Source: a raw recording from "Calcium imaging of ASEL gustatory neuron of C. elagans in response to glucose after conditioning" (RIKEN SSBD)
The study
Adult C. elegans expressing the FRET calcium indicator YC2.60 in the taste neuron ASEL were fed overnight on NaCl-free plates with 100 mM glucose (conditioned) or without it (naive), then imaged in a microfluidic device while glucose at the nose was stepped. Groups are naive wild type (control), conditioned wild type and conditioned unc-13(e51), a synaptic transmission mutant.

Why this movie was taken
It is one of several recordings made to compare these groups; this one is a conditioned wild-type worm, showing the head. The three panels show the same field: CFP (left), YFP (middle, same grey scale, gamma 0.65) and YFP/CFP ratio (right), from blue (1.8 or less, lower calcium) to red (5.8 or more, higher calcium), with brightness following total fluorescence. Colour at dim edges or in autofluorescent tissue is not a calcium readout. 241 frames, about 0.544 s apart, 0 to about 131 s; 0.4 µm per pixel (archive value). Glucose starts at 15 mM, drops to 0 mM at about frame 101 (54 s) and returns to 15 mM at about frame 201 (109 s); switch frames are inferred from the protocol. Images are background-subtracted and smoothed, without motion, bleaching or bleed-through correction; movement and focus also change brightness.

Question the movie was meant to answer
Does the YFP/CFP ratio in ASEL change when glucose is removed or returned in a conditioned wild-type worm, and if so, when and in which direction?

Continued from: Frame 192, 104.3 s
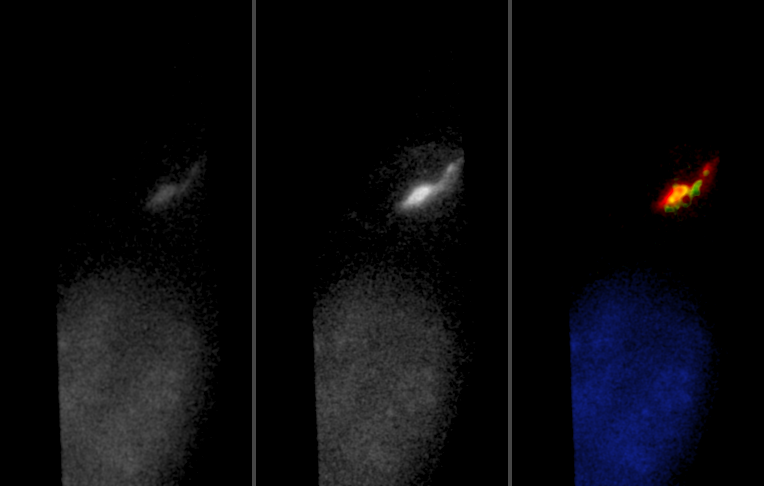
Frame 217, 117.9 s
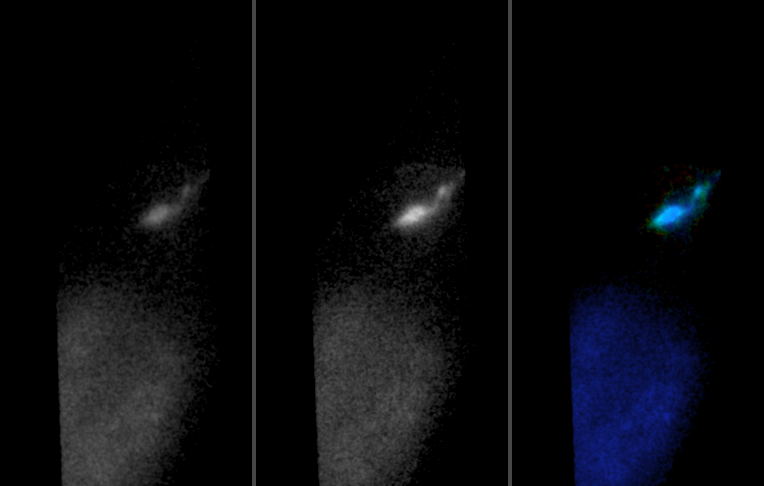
ASEL's calcium falls steadily after the inferred return of glucose, ending the raised state that had lasted about 55 s. The soma's ratio first climbs back to its peak range, about 5.4 to 5.7 from 104.8 to 108.6 s, and is still high at the switch (109.2 s). It starts down by 110.3 s, about 1 s later, reaches mid-scale by 111.3 s and keeps falling more slowly to about 2.45 by 117.9 s. CFP brightens while YFP dims, as expected when YC2.60 loses calcium. The head moves forward and back during this fall, yet the ratio never clearly reverses, and the presumed intestine's ratio stays low, so motion or a field-wide optical change explains it poorly.

Glucose probably lets ASEL repolarise and its calcium channels close, while pumps and exchangers clear calcium; slow release by YC2.60 may stretch the later fall. Because the signal can drop this far within a few seconds, sensor lag did not hold the preceding plateau. Opposite changes at the two switches strengthen the off-response reading, although flow or osmolarity could contribute; an unc-13 worm given the same step falls too, so fast synaptic inhibition is probably not required. The easing at 100 to 102 s was not lasting adaptation, since calcium returned to its peak range before glucose came back.

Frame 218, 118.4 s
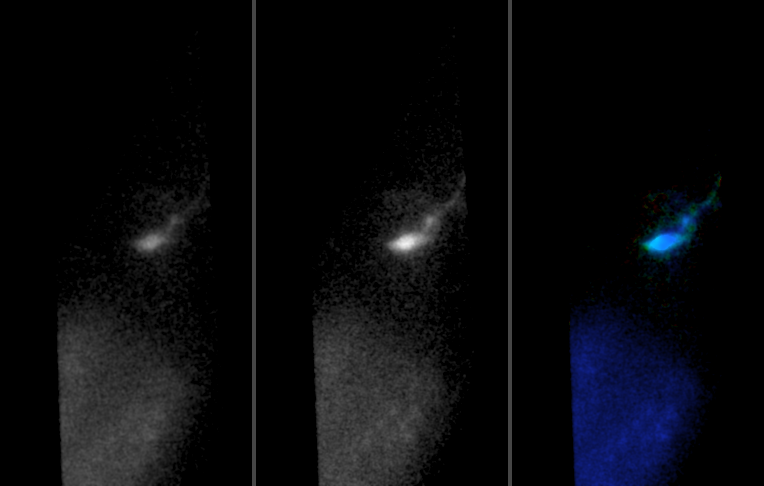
ASEL's calcium stays low about 9 s after the inferred return of glucose, with little net change in this single frame. The soma's core holds a ratio well below mid-scale and perhaps slightly lower than at 117.9 s, a difference too small to separate from flicker. Clearance probably still matches or slightly exceeds calcium entry, and slow calcium release by YC2.60 could stretch any remaining fall.

The worm pulls its head back about 11 µm, probably with body-wall muscle: the soma and the front of the presumed intestine retreat together, and the soma turns more across the head. The retreat simply brings a longer stretch of the dendrite into view, as in earlier retreats, so it says nothing about a change in the dendrite itself. Because the low ratio survives this jump and rotation, while YFP in the core stays bright, neither displacement nor simple loss of YFP readily explains the fall after glucose returned.

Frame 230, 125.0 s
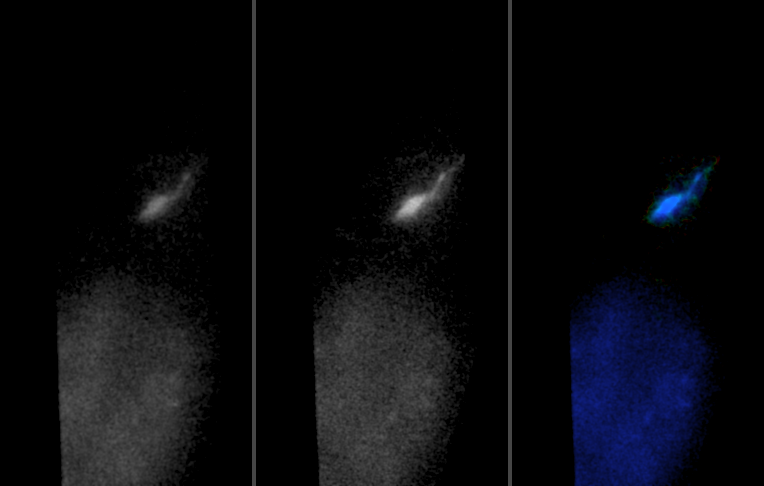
ASEL's calcium keeps drifting down slowly, about 16 s after the inferred return of glucose, and shows no rebound. The soma's ratio slips a little further, from about 2.3 at 118.4 s to about 2.1 at 125.0 s. This slow tail after the faster initial fall fits pumps and exchangers clearing the last of the calcium while channels stay mostly closed, with slow release by YC2.60 stretching it. CFP and YFP both dim over this stretch, YFP slightly more, so focus or some bleaching may account for part of so small a step.

The level is now below the mid-scale starting ratio and slightly below the lowest level reached before removal, and the few-second swings seen earlier in 15 mM glucose have not returned. Glucose return may therefore hold ASEL more quiet than the earlier steady glucose did, perhaps through hyperpolarisation, though that is a guess; a sensor near its calcium-free floor would also hide small swings.

The worm eases its head forward, probably with body-wall muscle, carrying soma and presumed intestine together as the soma turns toward its dendrite. The earlier forward push at 104.3 s accompanied a higher ratio, so movement alone explains this decline poorly.

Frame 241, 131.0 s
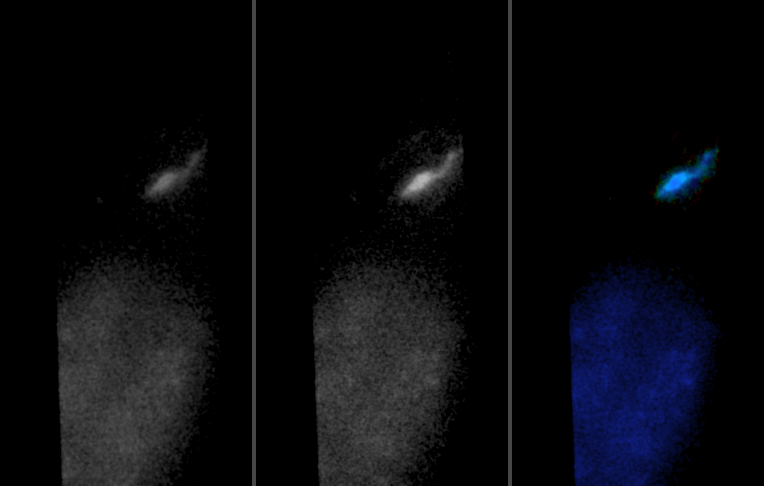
ASEL's calcium stays low to the end of the recording, about 22 s after the inferred return of glucose, so the fall is sustained. The soma's ratio edges up by 127.7 s, dips at 128.8 s and ends slightly above its 125.0 s level, still well below mid-scale. The slow decline has therefore levelled off: calcium entry and clearance are probably close to balance. CFP and YFP both dim, CFP slightly more, as the head advances, so a little calcium may be re-entering, but focus could also produce so small a rise. Some bleaching cannot be excluded, yet it cannot explain the low ratio as a whole, which came from CFP brightening within seconds of glucose return.

In this one conditioned worm, ASEL's calcium rises when glucose is removed and falls when it returns, consistent with an off-response on an unsteady baseline. The recording alone cannot show whether ASEL senses glucose itself or receives synaptic input, or whether conditioning matters; the unc-13 and naive worms address those questions.

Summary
ASEL, a taste neuron with a dendrite to the nose, turns chemical changes into membrane voltage and calcium entry, which pumps and exchangers reverse. YC2.60 reports that calcium as YFP/CFP ratio. In 15 mM glucose (0–54 s) the soma's ratio starts mid-scale (about 3.5) and swings between about 2.4 and 4.3 over several seconds: down by 7.6 s, up by 24.0 s, highest at 31.7–33.3 s and low again (2.5) by 52.4 s. At the inferred removal it starts up (54.6 s), passes 4 by 55.1 s and nears the top of the scale by 56.8 s. Calcium then stays raised for about 55 s, easing slightly (means about 5.4 to 4.9), with dips such as 102.1 s reversing; it is back in its peak range from 104.8 to 108.6 s. After the inferred return the ratio starts down within about 1 s, reaches mid-scale by 111.3 s and 2.45 by 117.9 s, and stays near 2.2 to 131.0 s. ASEL probably depolarises when glucose leaves and repolarises when it returns. The worm pushes and withdraws its head throughout, probably with body-wall muscle, with at most a weak effect on the ratio.

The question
Yes: in this conditioned worm ASEL's ratio rises when glucose is removed and falls when it returns. The rise begins at the inferred switch, is clear by 55.1 s and peaks from 56.8 s; 84.1 s shows the raised state. The fall is clear at 111.3 and 117.9 s and persists at 131.0 s. Opposing CFP and YFP changes and the presumed intestine's steady low ratio support a calcium response. Two other conditioned worms, two naive worms and one unc-13 worm from the same set also rise within a second or two of removal and end low after return, so the direction is reproducible, does not need conditioning and probably does not need fast synaptic transmission. Limits remain: switch times are inferred, the baseline is unsteady, motion and focus are uncorrected, and flow, osmolarity, peptides and gap junctions are not excluded.

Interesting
1. ASEL's calcium swings in steady glucose before removal, but barely after return. The neuron may carry spontaneous or network-driven activity that glucose return suppresses. Several other worms also swing or drift early and are quiet at the end. Confidence is low to moderate, since only 22 s follow return and a sensor near its floor would hide small swings. Longer constant-glucose recordings in wild type and unc-13, with a calcium-insensitive reference, would test this.

2. Calcium stays high for about 55 s without glucose, so ASEL may signal continuing absence as well as the step down. Sensor lag cannot explain this, because the ratio falls within seconds when glucose returns (time constant about 3.5 s). Around 40 s after removal this worm keeps about four-fifths of its initial rise, the other two conditioned worms about half to two-thirds and the two naive worms about a quarter to a half, which hints that conditioning prolongs the response. Confidence is moderate for the plateau but low for the conditioning effect, which rests on three worms against two. More naive worms, longer removals, a lower-affinity sensor and voltage recording would help; equal-osmolarity sorbitol and flow-only switches would test specificity.

3. The final ratio (about 2.2) lies below the start (3.5) and slightly below the level just before removal (2.5). Most of the other worms also end below their pre-removal level, including a naive and an unc-13 worm, so it is not specific to conditioning. Glucose return may hyperpolarise ASEL, or the earlier level may include residual activity. Confidence is low, because bleaching or focus may contribute. Repeated steps, mock-switch bleaching controls and voltage recording would help.

